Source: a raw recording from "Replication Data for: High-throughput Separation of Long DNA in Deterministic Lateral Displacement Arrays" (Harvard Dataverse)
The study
The authors push purified, dye-stained DNA by pressure through PDMS pillar arrays (deterministic lateral displacement, in which steric contact with pillars can shift large objects sideways) and test how DNA length, concentration and flow speed affect its path. There are no cells or enzymes; motion is passive.

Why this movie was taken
It is one of a series at several pressures and lambda concentrations, mimicking long DNA in a background of short fragments. Phage lambda DNA (48.5 kbp, 3.7 µg/mL) is mixed with a 0.25-10 kbp ladder (100 µg/mL) in 1x TE with Pluronic, at 10 mbar (mean speed in the gaps about 130 µm/s). The sample enters along one side, beside DNA-free buffer. The view is the outlet region; flow is probably right to left. Two panels show the same region simultaneously through a colour splitter, not registered: left lambda (YOYO-1), right ladder (YOYO-3); this assignment is inferred and bleed-through is uncorrected. Pillars are unstained (pitch about 18 µm, gaps 2.8 µm). 10x widefield, 1.6 µm/pixel; 220 consecutive frames, 51.7 ms apart (exposure 50 ms), 54.28-65.61 s of a 120 s recording. Flow start is unknown. Contrast is fixed per panel; brightness is not comparable between panels.

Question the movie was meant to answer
Where across the array width does each DNA sample lie at the outlet at this pressure and concentration?

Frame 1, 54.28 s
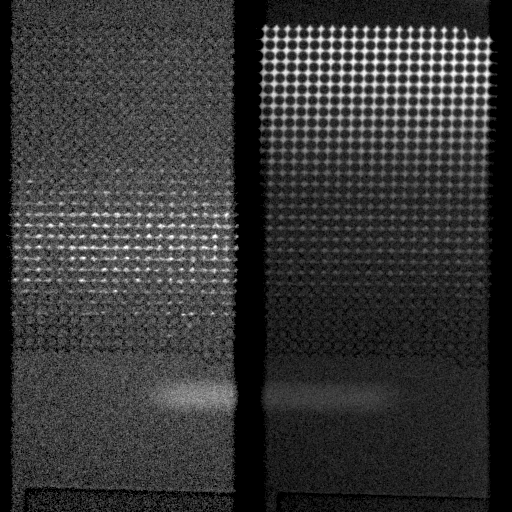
This is a passive sorting system: flexible DNA coils carried by pressure-driven buffer through a forest of pillars. In deterministic lateral displacement, small objects follow the streamlines zigzagging around the posts, while objects that are effectively too large are pushed by steric contact into the neighbouring stream at each pillar and drift sideways. Relaxed lambda coils are known to have a radius of gyration below a micrometre, but their contour of over 16 µm lets shear stretch them, so their effective size depends on flow. Here the test is where lambda exits amid excess short fragments at 10 mbar.

The two populations already lie apart. The ladder fills the gaps as a nearly continuous lattice along one side, presumably the sample-entry side, and fades over roughly the first third of the width. Lambda is sparse there and concentrates about two-thirds of the way across, in a band with patchy, fading edges, consistent with sideways displacement that varies between molecules. Its signal is granular, suggesting individual molecules or small groups, though streaking along the flow partly reflects travel of about 6 µm per exposure. The weak ladder-channel signal at lambda's position may be bleed-through or displaced longer fragments. One frame cannot show whether this distribution is steady.

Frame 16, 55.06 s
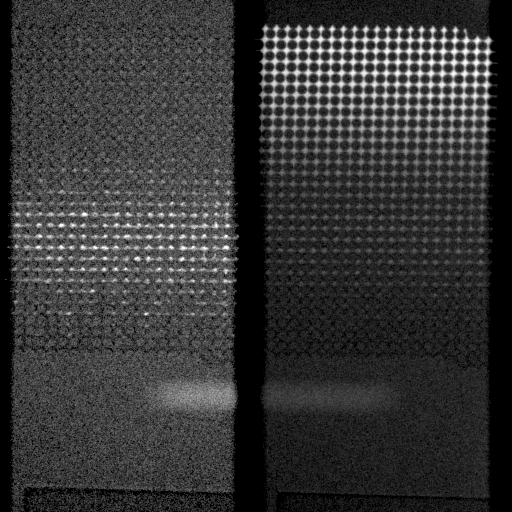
Over this 0.8 s, lambda keeps passing through the outlet while its average distribution holds. The band stays centred in the same lanes, about two-thirds of the way across, although its bright grains rearrange from gap to gap. Grains that can be followed average only about 50–60 µm/s, because fluid slows in the wider space beyond each gap, so a typical molecule covers two to three pillars and only a small part of the population in view has been replaced. This supports short-term steadiness but does not test it over longer times.

Toward the presumed upstream edge, faint lambda signal bridges adjacent lanes, most clearly around 54.7–54.9 s. These links lie in the narrow gaps between successive pillars of a row and stay in the same gaps while grains stream past, so a passing dense group is unlikely. The tilted pillar rows force a little fluid through these side gaps, and lambda there may be starting a zigzag step into the next lane. Lambda draped around a pillar would look similar, and this short interval does not show which way it moves.

The most displaced lanes carry only intermittent grains, as expected for a sparse tail. The ladder profile does not visibly change, consistent with short fragments remaining largely undisplaced.

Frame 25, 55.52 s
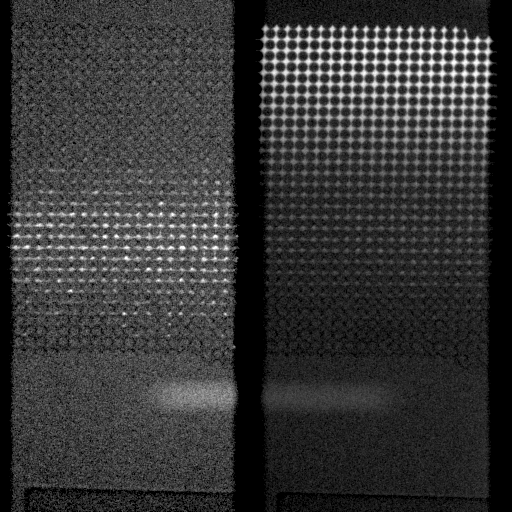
Lambda coils keep advecting through the same displaced lanes, and the average profile holds, with no sign of the band drifting sideways. In a sparse lane at the displaced edge, grains can be followed moving in the inferred flow direction. One advances nearly two pillar spacings in 0.46 s; another covers about one spacing and then nearly pauses between 55.21 and 55.42 s. That uneven pace fits coils slowing where the channel widens beyond each gap, although brief snagging on a pillar cannot be excluded.

Cross-flow links remain in several gaps between successive pillars in the upstream half, at the same sites throughout, so lambda there is lingering rather than streaming by. In one of them the signal creeps toward the less displaced lane, at only a few micrometres per second. That is the direction expected of a zigzag step, in which slow fluid carries a coil back through the tilted pillar row toward the entry side. The ladder distribution remains unchanged.

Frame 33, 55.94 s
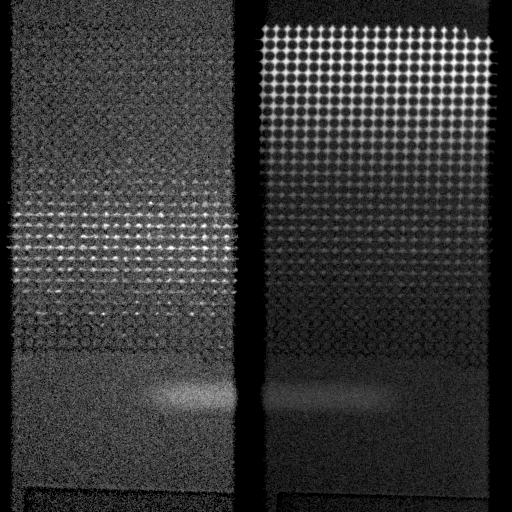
Lambda continues to move by a repeating stop-and-go transit. In a lane on the displaced edge of the band, one grain sits nearly still until 55.57 s, stretches into a streak along the flow by 55.68–55.73 s, then shows as a compact spot about one pillar spacing farther downstream by 55.88 s and streaks again at 55.94 s. That is roughly 60 µm/s averaged over a period. It fits slow residence in the open space between pillars and a fast passage through each gap, and the regular rhythm makes chance snagging less likely. The streaks mix travel during exposure with any real stretching of the coil.

In the upstream half, a second and much slower motion runs across the flow. From one lane of the band, lambda signal extends into the gap between two successive pillars on its entry side, and it stays there while grains stream past. Its site is fixed and its advance points toward the less displaced lane, so this looks like the start of a zigzag step rather than a passing group.

A few grains remain in the most displaced lanes. The lambda band and ladder profile stay steady.

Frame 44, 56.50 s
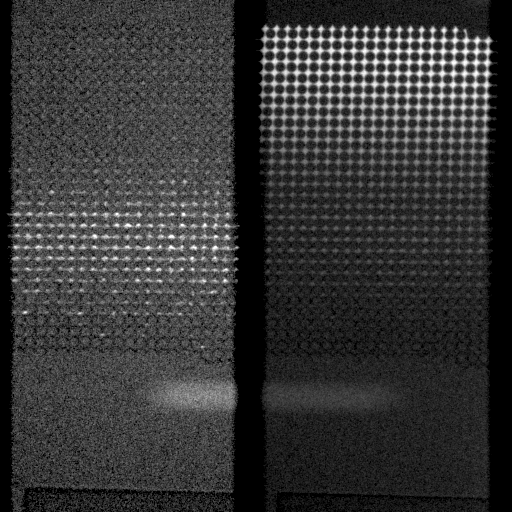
Lambda is now seen moving between lanes as well as along them. In the band's upstream half, a small spot of lambda lies midway through the gap between two successive pillars at about 56.1 s and is close to the less displaced lane by 56.4–56.5 s, while a tail starts out from the next gap downstream along the same row. Both point toward the entry side. This is what a zigzag step should look like: pillar rows tilt away from the entry side, so each row must leak a little fluid back across it, and a coil that strays into that leak is carried into the neighbouring lane.

Along the flow, stop-and-go passage continues. In a sparse lane near the displaced edge, one bright grain, probably a single molecule or small cluster, sits compact and almost still at 56.04–56.14 s, draws out at 56.25–56.30 s, and is compact again about one pillar spacing downstream by 56.40–56.50 s, roughly 50 µm/s. It holds its lane, as pillar bumping predicts, but so would a zigzagging molecule between crossings; one or two pillars cannot separate these.

The lambda band and ladder distribution are otherwise unchanged, so these exchanges do not visibly shift the outlet profile.

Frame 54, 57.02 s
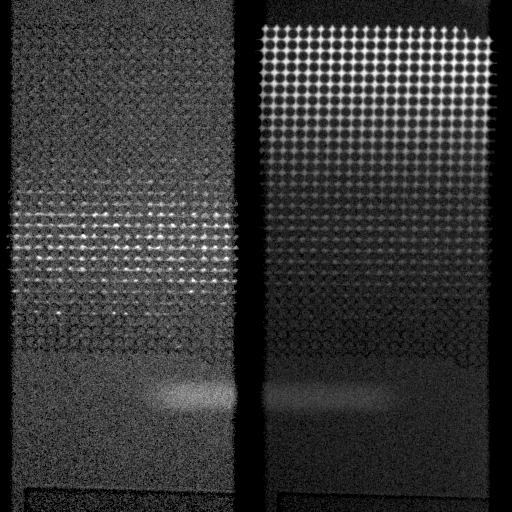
Lambda keeps flowing through its displaced lanes without shifting the outlet profile, while single lane crossings finish and continue within it. The spot that was crossing between two pillars merges with the less displaced lane by about 57.0 s, roughly 1.5 s after it set out, and the one in the next gap downstream is now about midway. Crossing one row thus takes several times longer than moving one pillar along the lane, as expected if only a small leak of fluid passes through each row.

The clearest tracer along the flow is a bright grain in the sparse lane at the displaced edge, probably one molecule or a small cluster. It advances about two pillar spacings downstream in 0.52 s, roughly 65–70 µm/s, and stays in lane. A period-averaged speed near half the mean gap speed is reasonable: fixed flow through a 2.8 µm gap must slow as it spreads into the wider space beyond.

Farther down the same lane, a fainter spot stops at about 56.6 s against the entry-side edge of the lane, where a side gap opens, and has not moved on by 57.02 s. A few faint grains occupy even more displaced lanes, and two can be followed for about one spacing, so the far tail is mobile DNA and not only material stuck to pillars. The ladder profile is unchanged.

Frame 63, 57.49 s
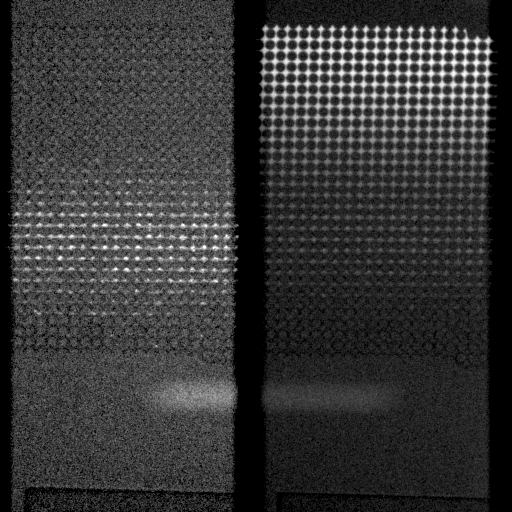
Lambda keeps travelling in step-like fashion while the outlet profile holds. In the sparse lane at the displaced edge, a bright grain and the pair upstream of it, probably single molecules or small clusters, can be followed together. The bright grain rests compact until 57.07 s, streaks along the flow at 57.18 s, rests again one pillar spacing downstream at 57.28–57.33 s, and has drawn out nearly two spacings from its start by 57.49 s. That is roughly 70 µm/s, and the spacing barely changes, as expected for coils carried by the same steady stream.

Not every molecule keeps that pace. The fainter spot ahead of them stays beside the same pillar for the whole interval, at the entry-side edge of the lane, and the bright grain reaches it at 57.49 s. It may be held on the pillar or sitting in slow fluid at the mouth of the side gap.

In the band's upstream half, the lambda crossing between two pillars moves from mid-gap at about 57.2 s to the edge of the less displaced lane by 57.49 s. This second transfer toward the entry side supports zigzag steps over DNA merely draped around a pillar. The ladder remains undisplaced.

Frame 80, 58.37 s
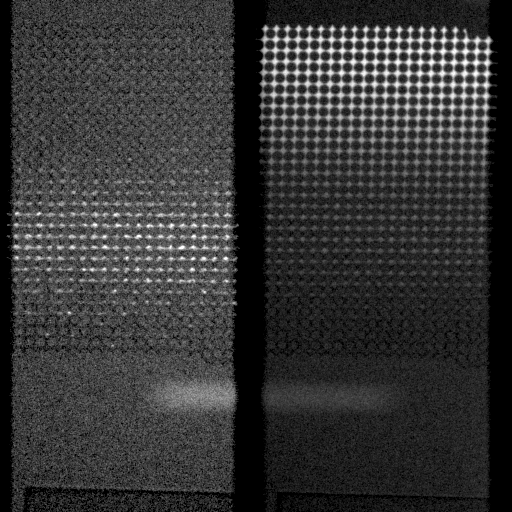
Lambda supply fluctuates within individual lanes, yet the molecules leave from the same lateral positions. In a lane toward the displaced side of the band, a sparse stretch is followed by a denser group, and the leading edge of that group moves about three pillar spacings downstream in 0.88 s, roughly 60 µm/s, without leaving its lane. The group stays fairly compact, so its coils share a similar average pace, and such unevenness probably reflects random spacing between molecules arriving from upstream.

In the sparse lane at the displaced edge, a bright grain passes the halted spot at about 57.6–57.8 s and leaves it behind. The halted spot lets go only at about 58.1–58.3 s, when signal draws out along the flow, after about 1.5 s in one place. A molecule can therefore be delayed while others in its lane move on, by a reversible hold or by slow fluid beside the pillar.

At a typical 55 µm/s, lambda has now crossed about 60% of the visible length since the first note. More than half of the molecules have therefore been replaced while the band stayed about two-thirds of the way across. It still cannot show lateral stability upstream or over the whole run. The lambda that was crossing between pillars joins the less displaced lane by about 57.8 s, the far tail remains sparse, and the ladder stays concentrated along its entry side.

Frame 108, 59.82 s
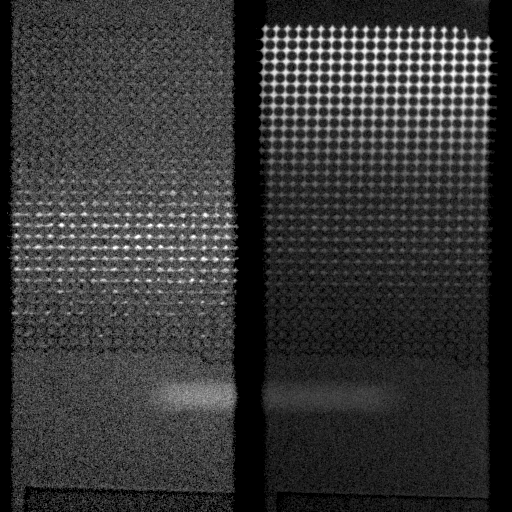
Lambda has now had time to move most of the way through the view since the first note: 5.5 s at a typical 55 µm/s is about 85% of the visible length, so most of the molecules first seen have probably left, though slow ones may remain. Their replacements still occupy the same band about two-thirds of the way across. The outlet position therefore seems to be set by the array and flow rather than by one passing batch, although 5.5 s cannot exclude slow drift.

A grain in the most displaced lane, probably a single molecule or small cluster, can be followed through the whole interval. It advances about six pillar spacings at roughly 70–75 µm/s, pausing at each open space, and stays in lane. The far tail is therefore mobile lambda pushed farther than most, travelling at a pace similar to the band's.

Supply is not equally steady everywhere. The sparse lane at the displaced edge has been thinning since about 57 s, from its upstream end first, so fewer molecules are arriving there; the less displaced flank only fluctuates. Faint lambda signal again lingers for more than a second in gaps between successive pillars of the band and creeps toward the entry side, so lane crossings continue. The ladder profile is unchanged.

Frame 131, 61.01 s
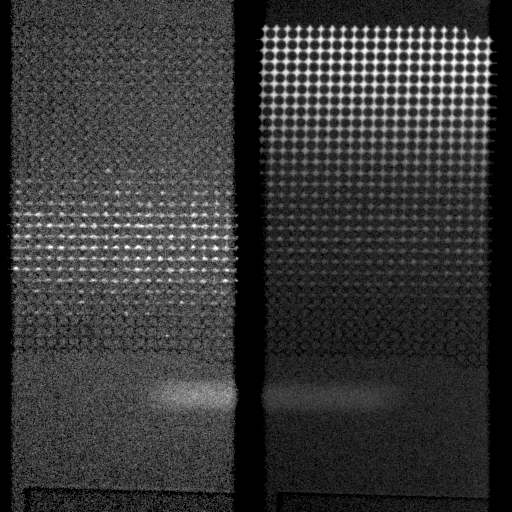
Lambda keeps leaving in the same displaced band, and its outer lanes show that molecules in one lane need not keep pace. One grain, probably a single molecule or small cluster, advances about three and a half pillar spacings between 59.82 and 60.59 s (roughly 80 µm/s) and catches up with a slower one. The two merge at about 60.3–60.7 s, then a faint spot leads and a brighter one lags, as if the faster molecule had passed. A third, upstream in the same lane, covers about three spacings by 61.01 s (roughly 50 µm/s). All stay in lane. Coils riding closer to the floor, roof or a pillar would move more slowly, and passing fits molecules at different depths, which this view merges.

Supply to the lane nearer the band thins as a group passes out, while grains appear on the less displaced flank. These look like arrival fluctuations, as the band's centre does not move.

Near the presumed upstream edge, lambda again occupies gaps between successive pillars at 60.59–61.01 s. Its slow shift toward the less displaced lane, while the main stream rushes past, fits continuing zigzag steps. The ladder profile is unchanged.

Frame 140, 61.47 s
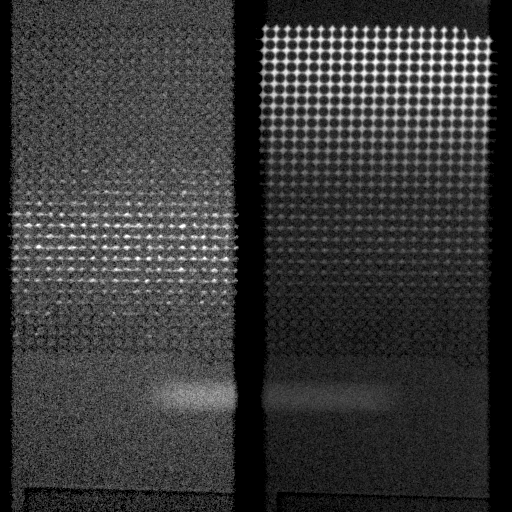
Lambda keeps streaming through the same displaced band, and its sparse flanks show that coils on both sides move at broadly similar rates. On the less displaced flank, one grain, probably a single molecule or small cluster, sits compact until about 61.11 s, then advances to about two pillar spacings downstream by 61.47 s, drawn into a streak (roughly 80 µm/s). On the far flank, another rests until about 61.16 s and gains only about one spacing. Both tracks are tentative, and over so few pillars the starting point within the stop-and-go cycle could explain the difference.

Toward the presumed upstream edge, a bright grain occupies one lane at 61.11–61.21 s, and a spot then lingers in the adjacent, less displaced lane until about 61.42 s before moving downstream. Two grains briefly side by side are more likely than one slipping across, because the lane crossings that can be followed take a second or more. Elsewhere in the band, such slow crossings continue: lambda in several gaps between successive pillars keeps edging toward the entry side through this interval.

The band's centre and the ladder profile do not shift.

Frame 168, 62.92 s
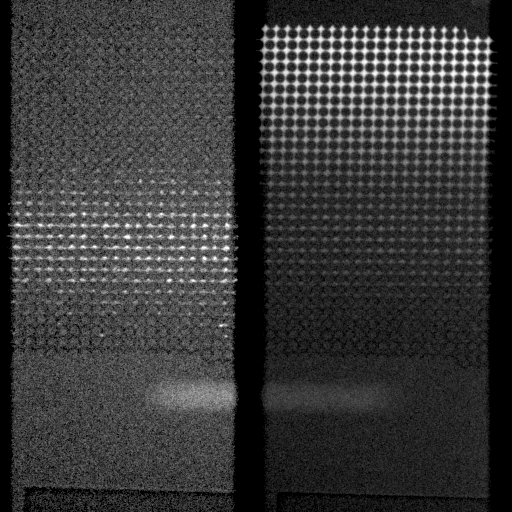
Lambda continues to exit in the same displaced band, while new molecules arrive in the far tail. One grain, probably a single coil or small cluster, can be followed in one of the most displaced lanes. It advances just over four pillar spacings in 1.45 s (roughly 50–55 µm/s) and stays in its lane, dimming each time it is drawn through a gap and brightening when compact. It has now kept this lane for about twelve spacings since it entered the view. In an array whose rows shift by only 1/50 per pillar, a pure zigzagger would also change lane just once in 50 pillars, so this is compatible with bumping but hardly tests it.

At 62.45 s a bright grain enters this tail from the upstream edge, streaks along the flow, and by 62.92 s has moved about one spacing, with a second spot following it in the same lane. A fainter companion lies in the next, more displaced lane. Their near-simultaneous arrival may be chance. The brighter one could be several associated lambda molecules, whose greater size would favour displacement, but brightness alone cannot show this.

The flank between band and far tail is thin, while the less displaced flank fills slightly, without a clear shift of the band's centre. In the band, lambda still edges slowly toward the entry side through gaps between successive pillars. The ladder profile is unchanged.

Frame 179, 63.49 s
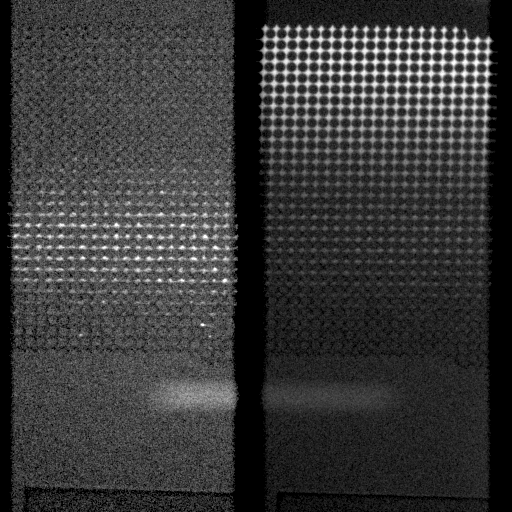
The far tail keeps being carried through the outlet at much the same pace as the band. The bright arrival, probably a single coil or a small cluster, stays in its lane and advances nearly two pillar spacings (about 55–60 µm/s). Its faint companion covers about one and a half (roughly 50 µm/s), a difference that the stop-and-go phase could explain. The grain farther downstream adds about two spacings and has now kept its lane for about fourteen, which is still well short of the 50 pillars between zigzag crossings in this array.

The bright grain rests compactly at 63.13–63.18 s, but at 63.02 s and again at 63.39 s, one spacing later, it appears as two spots 11–14 µm apart along the flow. Lambda's contour could span that distance if it were strongly stretched through a gap, but a fast hop within one exposure or two associated molecules would look similar.

The flank between band and far tail remains thin, while the band's centre and the ladder profile hold.

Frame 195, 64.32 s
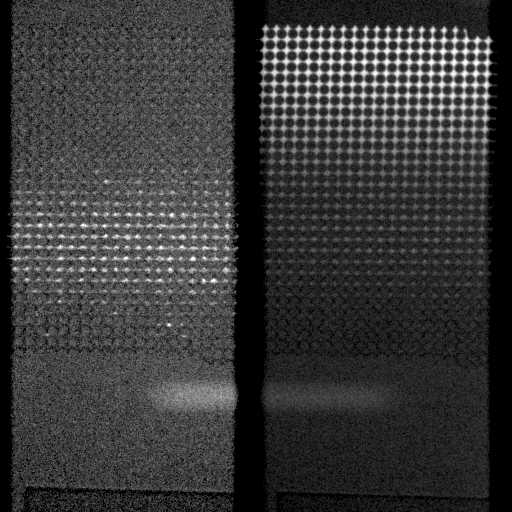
Lambda at the displaced edge still streams in lane, and the bright far-tail arrival now looks more like two separately moving pieces of DNA. It shows as a pair about 13 µm apart along the flow at 63.75 s, about 18 µm at 64.06 s and roughly 20 µm at 64.32 s, the rear spot fainter. Because the pair persists over many exposures, a fast hop during one exposure no longer explains it. Two molecules drifting apart is simplest, although dye-lengthened lambda, known to reach about 20 µm, could just span it if almost fully extended. A third, dim molecule travels just ahead in the same lane, and the bright one is gaining on it.

The leading spot of the pair advances about three pillar spacings (65 µm/s), but the companion in the next lane covers just over two (about 50 µm/s). The companion has lagged twice, so stop-and-go phase is a weaker explanation. The grain downstream in that same lane travels about 65–70 µm/s, so the lag probably reflects depth or pillar contact. That downstream grain has now held its lane for about seventeen spacings without a crossing.

The band and ladder profile hold.

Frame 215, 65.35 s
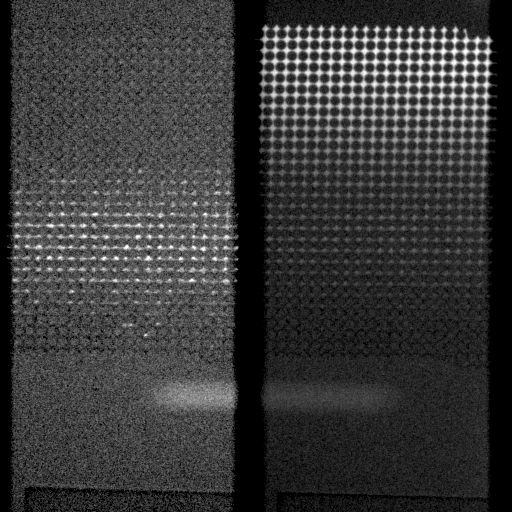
Lambda keeps leaving in the same displaced band, and the far tail settles an open question: the bright arrival's two spots belong to separate molecules. The leading spot advances about three and a half pillar spacings (about 60 µm/s), whereas the faint one behind covers just over two (about 40 µm/s). Their separation grows from about 20 µm to 35–40 µm by 64.83 s and roughly 45 µm by 65.35 s, well beyond the reach of one stretched lambda. The slower one probably travels at a different depth or rubs pillars more.

The companion in the next lane now makes about 60 µm/s, so its earlier lag was not a fixed property of that molecule. It is dim when drawn out at 64.83 s and bright when compact at 64.99 s, so calling it faint was partly a matter of transit phase. All three keep their lanes.

Within the band, lambda goes on creeping toward the entry side through gaps between successive pillars, some of it taking a second or more over one gap. Lambda in view has now been replaced roughly one and a half to two times with no visible shift of the band, and the ladder stays on its entry side.

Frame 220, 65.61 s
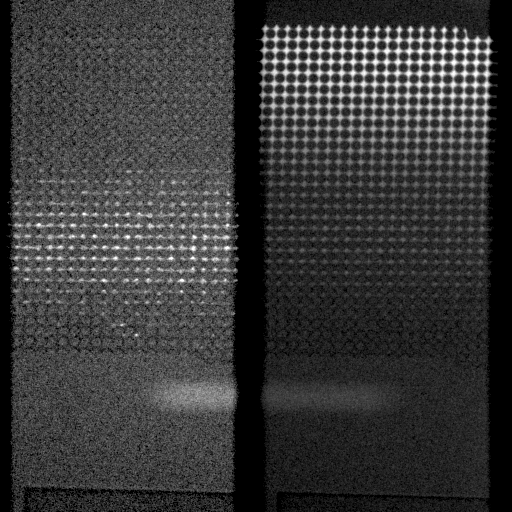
Lambda ends the record still leaving in its displaced band, with stop-and-go cycles visible in two neighbouring far-tail lanes. The leading bright molecule is compact from 65.40 to 65.56 s, after passing a gap, and is drawn out again by 65.61 s, nearly one pillar spacing beyond its starting point. Part of its elongated look at 65.35–65.40 s comes from a dimmer molecule just ahead in the same lane, which shows separately at about 65.50–65.56 s. The companion in the next lane is compact until 65.40 s, dims at 65.45–65.51 s as it passes the gap, and is compact again almost one spacing on. Both average roughly 50–65 µm/s and keep their lanes. The slow trailing molecule fades from view after 65.45 s, probably drawn out in a gap.

Over 11.3 s and nearly two local turnovers, lambda therefore lies about two-thirds across the array, with a sparse, mobile tail beyond, while the ladder stays mainly on its entry side. This supports steric displacement of lambda despite excess short DNA. The displacement looks incomplete, since lambda in the band still makes slow steps back toward the entry side. Its path upstream, its true stretching and the origin of the weak ladder-channel signal in its band remain unresolved.

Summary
Pressure-driven buffer carries flexible DNA coils through pillar gaps. Lambda molecules that bump pillars should drift sideways, whereas short fragments should follow the streamlines. A standard estimate for a 2.8 µm gap and 1/50 row shift puts the critical diameter near 0.6 µm (formula in PMC7702211), so even a relaxed lambda coil could bump. By 54.28 s the two populations already exit apart, so displacement itself happened upstream, out of view. Lambda coils move by stop-and-go transit, slow between pillars and fast through each gap, as seen at 55.57–55.94 s and 65.40–65.61 s. They average mostly 40–75 µm/s, typically about 55. Far-tail molecules keep their lanes, two of them across almost the whole view of 20 pillars. In the main band, by contrast, some lambda crosses slowly through the gaps between successive pillars, always toward the entry side, at about 3 µm/s and often for 1–2 s; two crossings complete between about 55.7 and 57.8 s. These look like zigzag steps, so lambda in the band probably mixes bumping with stepping back. Supply to individual lanes fluctuated, and one lane at the displaced edge thinned by half, yet the band held through nearly two replacements of its molecules. A bright arrival entered the sparse far tail at 62.45 s; its two spots separated to about 45 µm by 65.35 s, showing that they were different molecules. The ladder profile did not visibly change.

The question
At 10 mbar and 3.7 µg/mL lambda, measured from the entry side, lambda exits mainly at about 55–80% of the array width, centred at 67%, with fainter flanks and a sparse tail almost to the far edge. The band's centre moves by less than about a seventh of a lane over the record. The ladder is concentrated in roughly the first third, falling to half its peak at about 30–35% and fading gradually. The movie answers clearly for the main lambda band and only partly for the ladder, because part of the weak ladder-channel signal in lambda's band comes from lambda itself. One condition over 11.3 s cannot show how pressure or concentration matters.

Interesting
1. Part of the ladder-channel signal in lambda's band moves with lambda: it brightens in step with individual grains in the same lane but not in neighbouring lanes, by the same small fraction for dim and bright grains. This explains very roughly a third of the regular signal there. Bleed-through is likeliest, but YOYO-3 transferred onto lambda would look alike. The steady remainder could be displaced or diffusively spread ladder. A lambda–YOYO-1-only run would measure bleed-through.

2. Some lambda lies well beyond the main band (e.g. 56.50 and 62.92–65.61 s). That this DNA moves is certain; why it goes farther is not. No lane change was seen in about 140 pillar spacings of followed far-tail tracks, where pure zigzagging would predict nearly three, so persistent bumping is modestly favoured. Associated molecules, greater stretching or a different entry position are possible causes. Test with inlet-to-outlet tracking, single-molecule intensity calibration and more dilute lambda.

3. The slow crossings match a simple expectation: if each row leaks about 1/50 of a lane's flow, fluid in the side gaps should move at roughly 130/50, or 2.6 µm/s. The direction is firm; the match in speed is approximate, and why crossings are commoner in the upstream half of the view is unknown. Separately, one spot beside a pillar stayed put for about 1.5 s (56.6–58.1 s) while another molecule passed it, and molecules in one lane differed in pace (about 60 versus 40 µm/s at 64.32–65.35 s). Depth, slow fluid near side gaps or transient pillar contact could explain this. Confocal tracking alongside beads, with varied Pluronic, would separate them.

